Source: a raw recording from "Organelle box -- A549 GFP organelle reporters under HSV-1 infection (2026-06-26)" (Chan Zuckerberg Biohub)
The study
Live A549 human lung adenocarcinoma cells, each well carrying one GFP-tagged organelle marker, are left uninfected or infected with mCherry-tagged herpes simplex virus 1 (HSV-1) at MOI 3 and imaged on a spinning-disk confocal. For this marker the archive has 32 infected fields (wells B5, C5) and 9 uninfected fields (well A5).

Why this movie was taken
It is one infected field of that collection, not chosen for what it shows, and may be uneventful. Top left: GFP-tagged G3BP1, a stress granule marker, as a maximum projection that may not span the cells' whole depth. Top right: label-free phase, one plane. Bottom left: the virus's mCherry, which fills infected cells, one plane. Bottom right: Hoechst (DNA), one plane. Seven frames, at 0, 3, 6, 9, 12, 15 and 18 h after virus was added; cells can move, divide or detach unseen between frames. Scale 0.352 µm per pixel. Fluorescence is reduced in size and shown at fixed contrast with gamma 0.7; the brightest parts can saturate. No correction for bleaching, drift or focus. Fields of one well may overlap and are not independent replicates.

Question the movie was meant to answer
Do the G3BP1 signal, cell shape, DNA staining and viral mCherry change over 18 h after HSV-1 is added, and if so when and in which cells?

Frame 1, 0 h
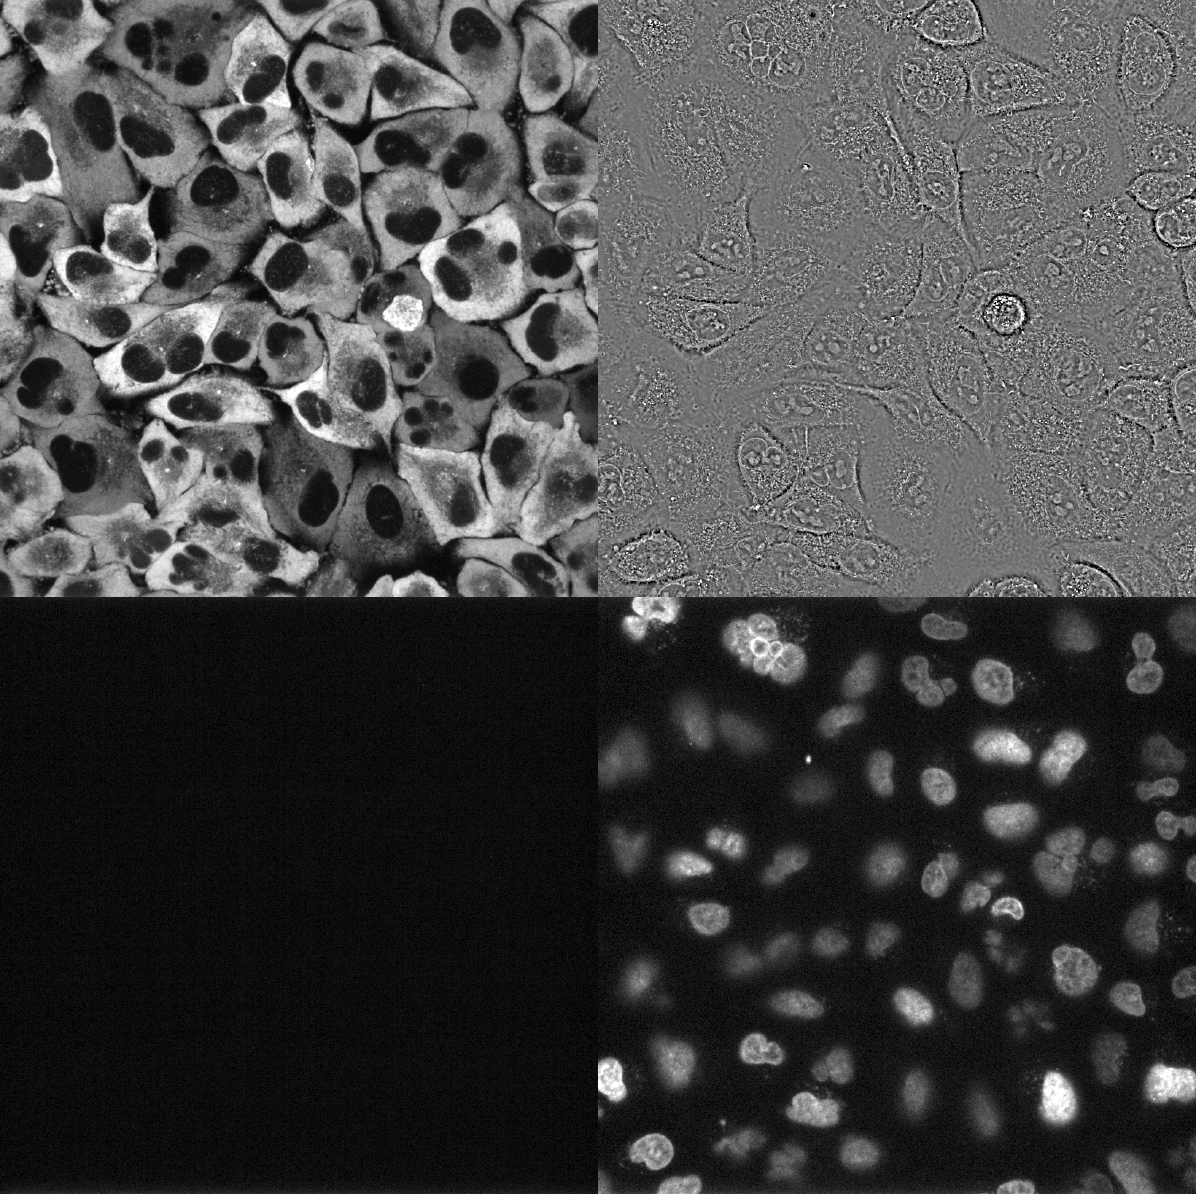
This near-confluent sheet of A549 lung carcinoma cells is at rest, with its stress-granule machinery disassembled. G3BP1 is an RNA-binding protein that normally stays dispersed in the cytosol. When stress kinases such as PKR phosphorylate eIF2α and translation initiation stalls, untranslated mRNA is released, and G3BP1 condenses with it into granules. HSV-1 challenges this pathway: it makes double-stranded RNA that can activate PKR, but in other work its ICP34.5, Us11 and vhs proteins counter PKR or limit granule formation. The experiment asks which side prevails as the virus takes over the nucleus.

Here G3BP1 fills the cytoplasm smoothly and is excluded from nuclei. Only scattered tiny puncta stand out, too few and small to call a stress response. Brightness differs widely between neighbours, probably reflecting tag expression and cell thickness. No viral mCherry is detectable, as expected before viral genes have been expressed.

The cells are mostly flat and spread, with nucleoli visible in phase. Many already have lobed or multiple nuclei, so irregular nuclear shape cannot later be taken as a viral effect by itself. One small, rounded cell with intense G3BP1 and compact, crescent-shaped DNA is probably dying, too early for viral replication to be the cause.

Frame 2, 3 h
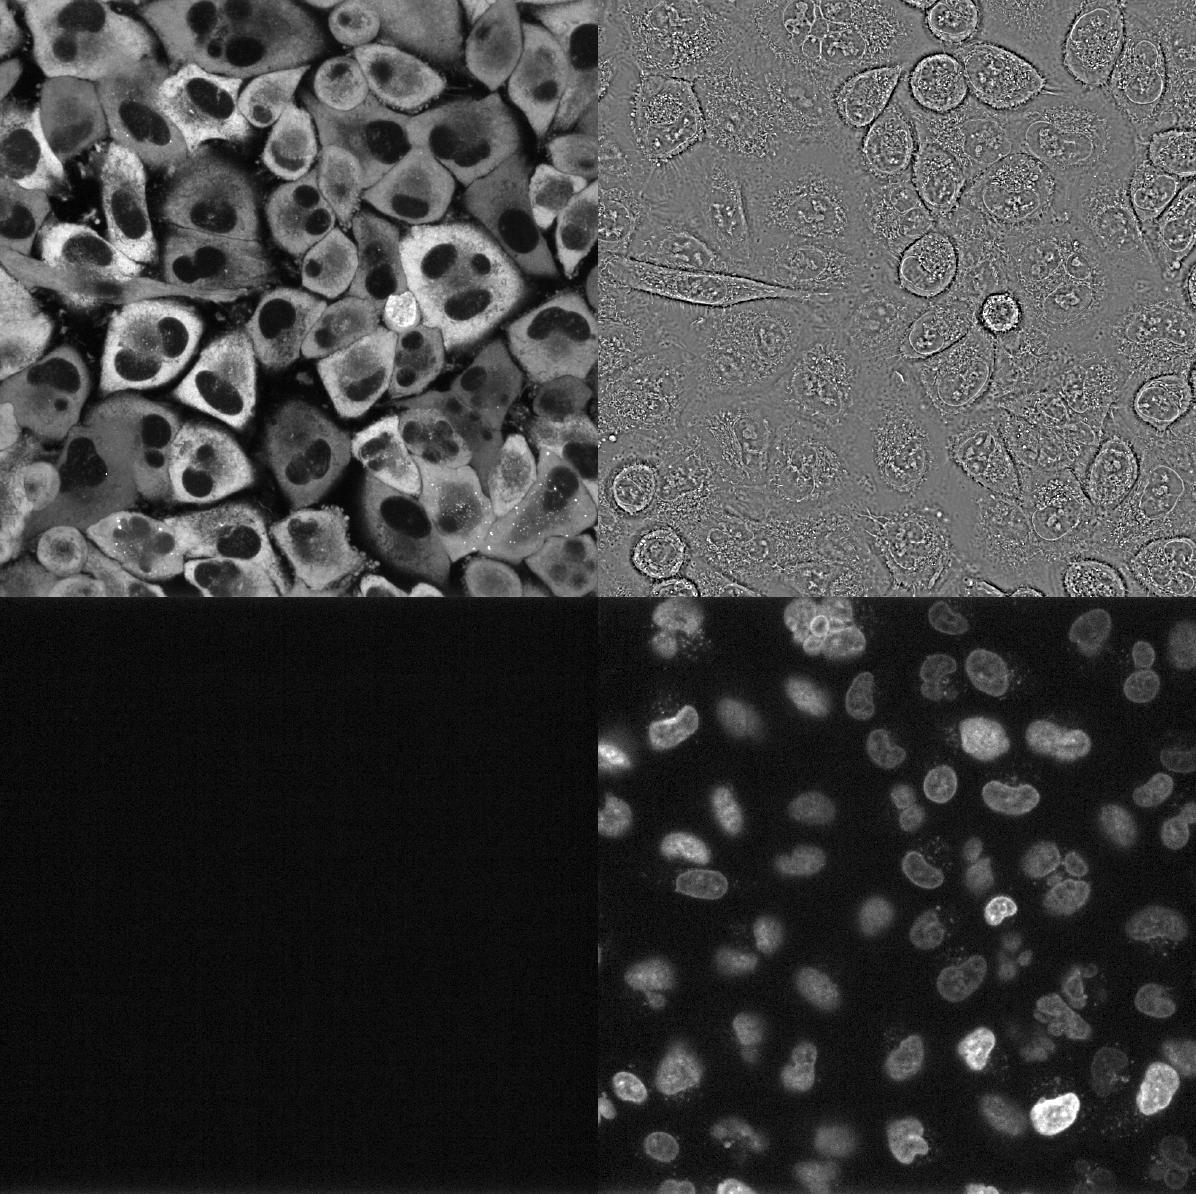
A small minority of cells have begun condensing G3BP1 into granules, while most of the sheet keeps it dispersed. The clearest are two neighbours at the lower right and a cell with a lobed nucleus near the lower edge, where discrete bright puncta now dot a still strongly diffuse cytoplasm. Only part of the pool has condensed, which fits a weak or early stalling of translation in those cells. Viral mCherry is still undetectable, so these particular cells cannot be identified as infected. Uninfected fields show no such clusters at this time, but nor do two other infected fields, so double-stranded viral RNA activating PKR is only one candidate and incidental stress in a few cells is another.

The cells have also drawn in their margins. Several are rounder, with sharper phase edges, and gaps have opened between neighbours, some lined with small protrusions or fragments. Uninfected cells stay flat over the same three hours, which argues against routine imaging or ordinary migration and makes early viral disruption of adhesion and cytoskeleton the likelier cause. Nuclei show no consistent DNA rearrangement, and the compact, probably dying cell remains attached.

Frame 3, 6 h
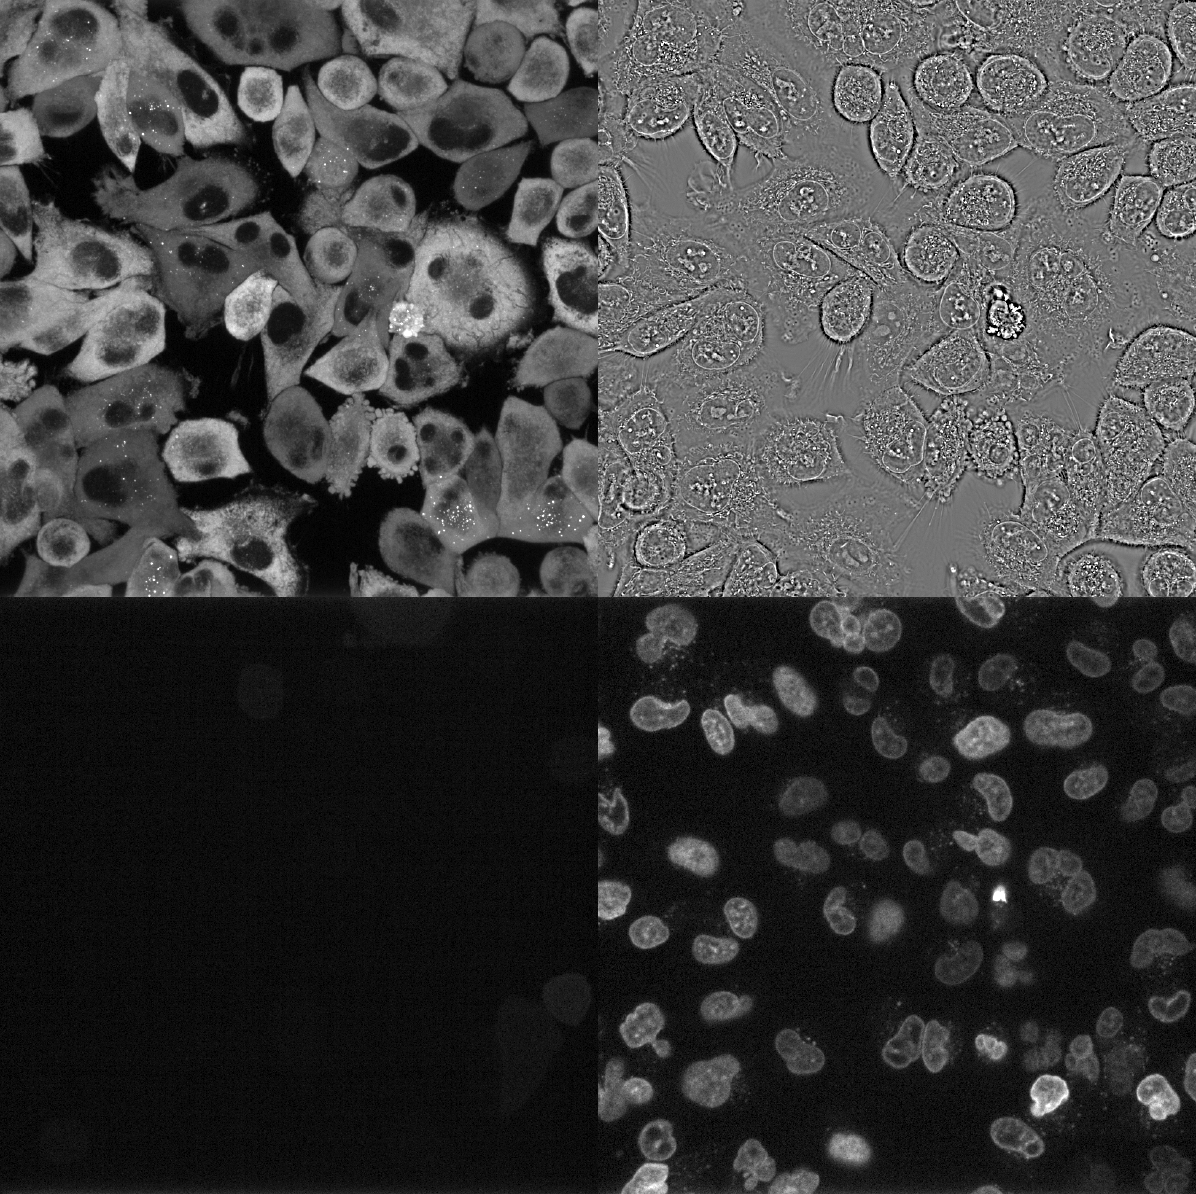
Viral gene expression has now become detectable in a few cells, and the granule response has spread through a larger minority. Faint mCherry fills several cells, including a rounded one in the upper part of the sheet and two neighbours near the right edge. Their G3BP1 looks smooth, whereas the cells with the clearest puncta, at the lower right, lower edge and upper left, lack detectable mCherry. Clusters of puncta have risen about tenfold since 3 h. Two other infected fields gain them by now and uninfected fields do not, so the granules are a response to the infected well even though individual granule-bearing cells show no viral marker. Those cells may be infected and merely earlier, with viral proteins blocking or dissolving granules once expression advances, or they may be responding to signals from infected neighbours. Most G3BP1 remains diffuse even where granules form.

Cells have retracted further, leaving wide gaps and retraction fibres, and two neighbours are covered in blebs, suggesting cortical contraction. The compact cell's DNA has collapsed to a bright point, strengthening the case that it is dying. Some nuclei show brighter rims and darker interiors, possibly early chromatin displacement by viral replication, though focus has also changed.

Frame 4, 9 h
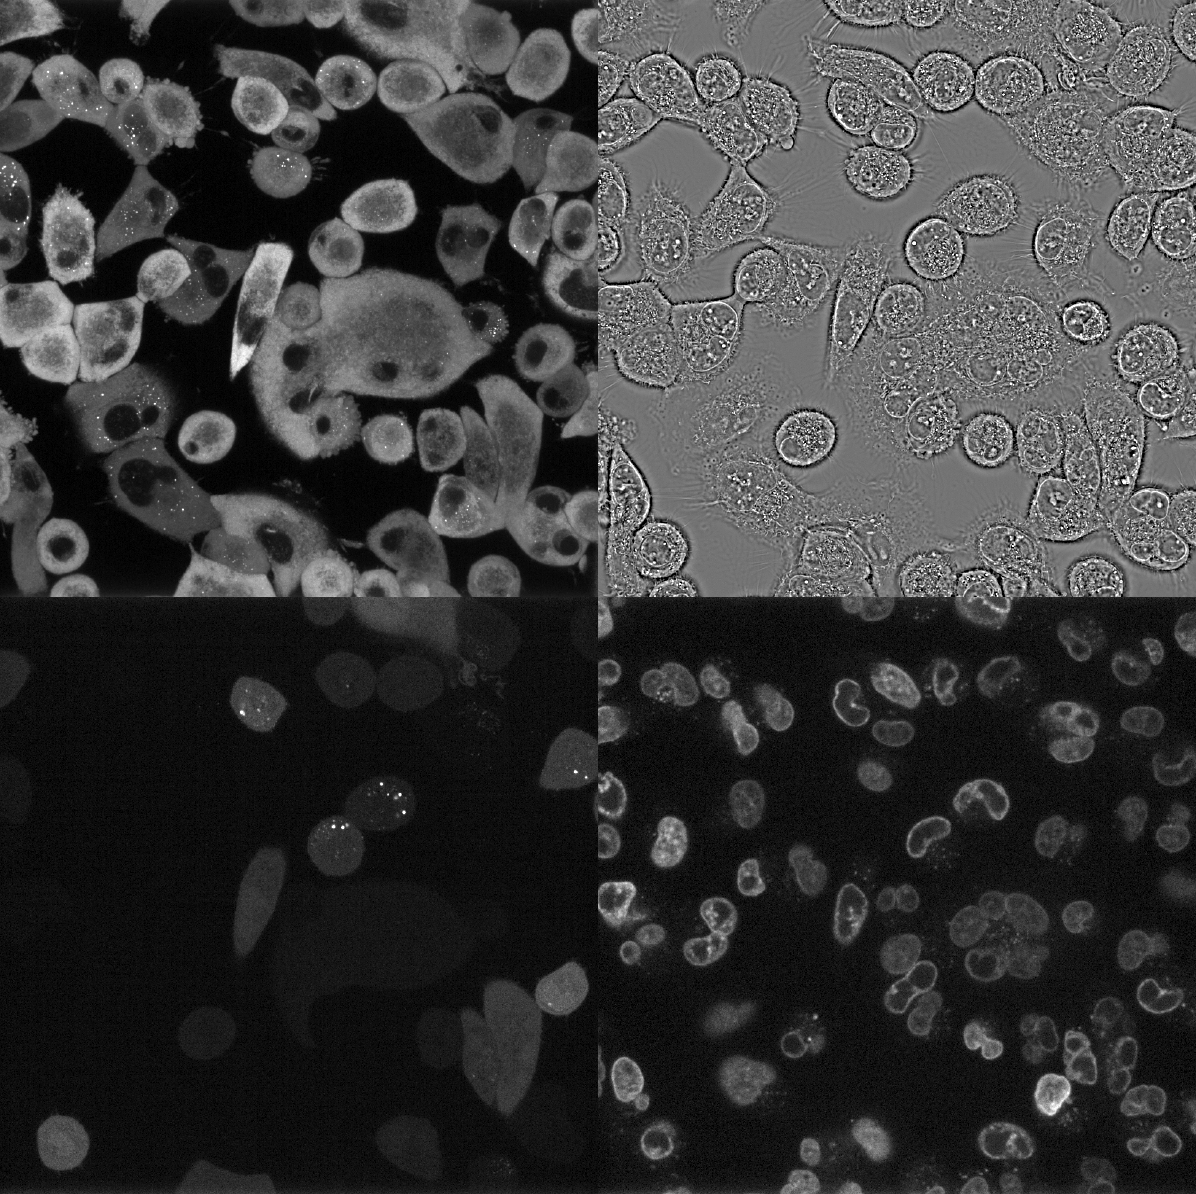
Infection has moved into strong viral expression: about a dozen cells now contain clear mCherry and others are faint, with the brightest mostly rounded, plus one large cell at the top edge. In some, mCherry also forms bright foci that lie inside the nucleus. In several of them, DNA is pressed into a rim or crescent around a dark interior, as expected when viral replication compartments displace chromatin (PMC5378911). About a third of nuclei now look rimmed, and none do in uninfected fields, which strengthens the earlier tentative reading.

Most strongly mCherry-positive cells keep G3BP1 smooth, while granules dot many mCherry-negative neighbours. The separation is not absolute, since one faintly positive rounded cell near the top has puncta. Granules also look fewer and smaller in the mCherry-negative cell at the lower right that had them most clearly. Viral suppression fits, but granules can also dissolve without detectable mCherry.

The large multinucleate cell has probably fused with neighbours, because continuous G3BP1 and faint mCherry now run through its curved arm around additional nuclei. HSV-1 fusion glycoproteins could do this, though overlap remains possible. Elsewhere, contraction continues, and the condensed cell has gone, detached or engulfed.

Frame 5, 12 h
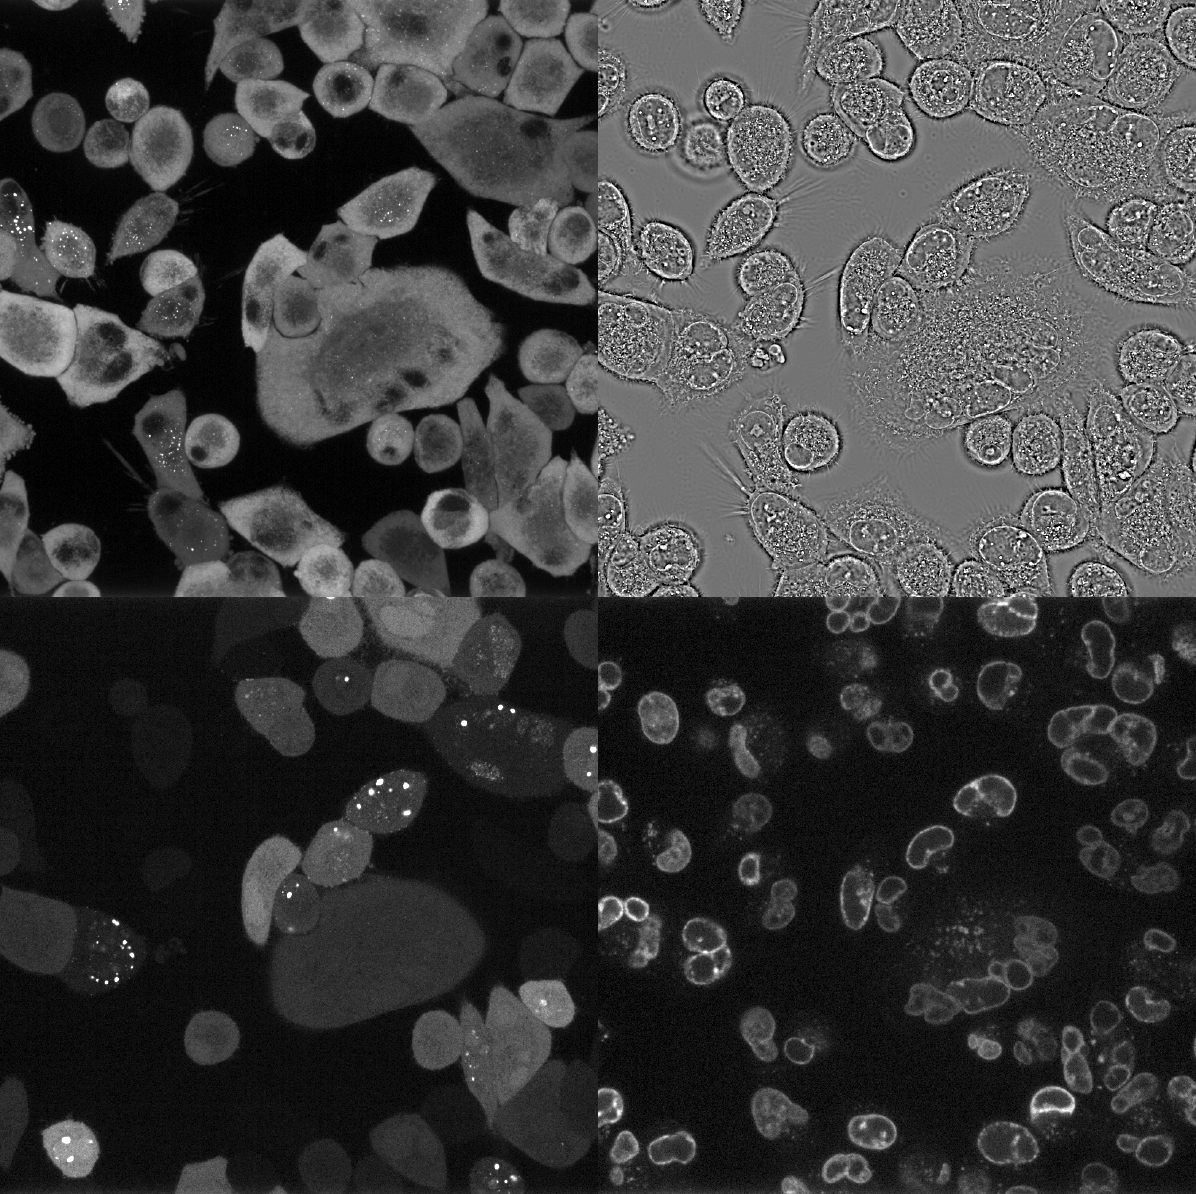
Infection has now spread into much of the sheet, and cell fusion has probably advanced. mCherry is detectable across about two thirds of the cell area, up from a quarter at 9 h. A left-side cell with none at 9 h now has bright foci inside its two rim-stained nuclei, so these are nuclear structures, perhaps replication or capsid-assembly sites. The large syncytium has absorbed its curved arm into one rounded body. mCherry and diffuse G3BP1 run through it without internal borders and its nuclei line up along one side, which strengthens fusion over overlap. Beside the left-side foci-bearing cell, two neighbours have lost the border between them and share uniform mCherry, so they have probably merged too. An upper-right multinucleate cell has probably taken in its granule-bearing neighbour, whose nucleus now lies among its own; few puncta remain there.

More nuclei have rim- or crescent-shaped DNA, consistent with growing replication compartments; mCherry marks mottled nuclear patches in a few upper-right cells.

Granules remain strongest in mCherry-negative or faint cells, now larger in some at the left. The lower-right cell that carried them earlier has become smooth as faint mCherry appeared and its DNA formed a crescent, which fits suppression. However, the cell above the syncytium with nuclear mCherry foci, oval and nearly smooth at 9 h, now has puncta separate from those foci. Viral expression therefore does not always prevent G3BP1 condensation; late PKR activation could explain this exception.

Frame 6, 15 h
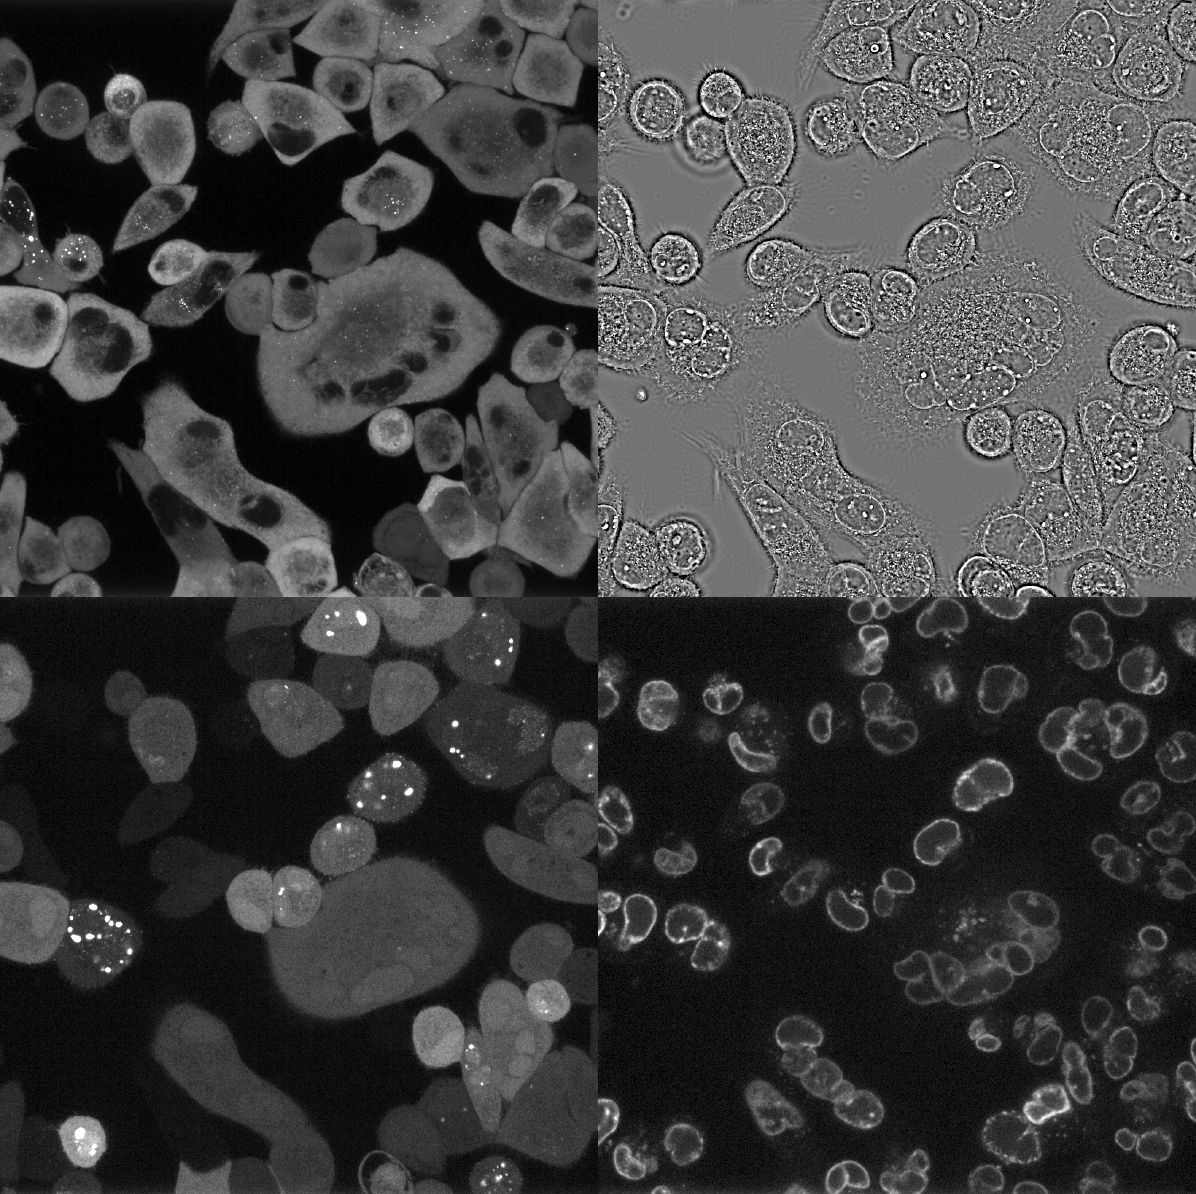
Another fusion event has probably just supplied a natural test of whether infected cytoplasm dissolves granules. At 12 h, a granule-filled, mCherry-negative cell left of the large syncytium lay beside a rounded mCherry-positive cell and near a spread mCherry-negative one. One elongated body now occupies their place, with several nuclei in a chain and uniform mCherry, dimmer than in the rounded donor, as expected from dilution. Its G3BP1 is nearly smooth. Viral factors shared through fusion could have dissolved the granules, though dilution or spontaneous disassembly is possible and the merger itself was not seen. Two mCherry-positive neighbours above the syncytium, still distinct in outline at 12 h, now also share one polygonal body with two nuclei.

Suppression remains incomplete: the foci-bearing cell above the syncytium, now polygonal, keeps its puncta, the strongly positive cell at the top edge has gained many, and an upper-right cell with bright mCherry foci now shows some. Faint cells at the left retain the largest granules.

mCherry has spread and brightened further, and DNA rims surround enlarged nuclear interiors in about half the nuclei, consistent with growing replication compartments.

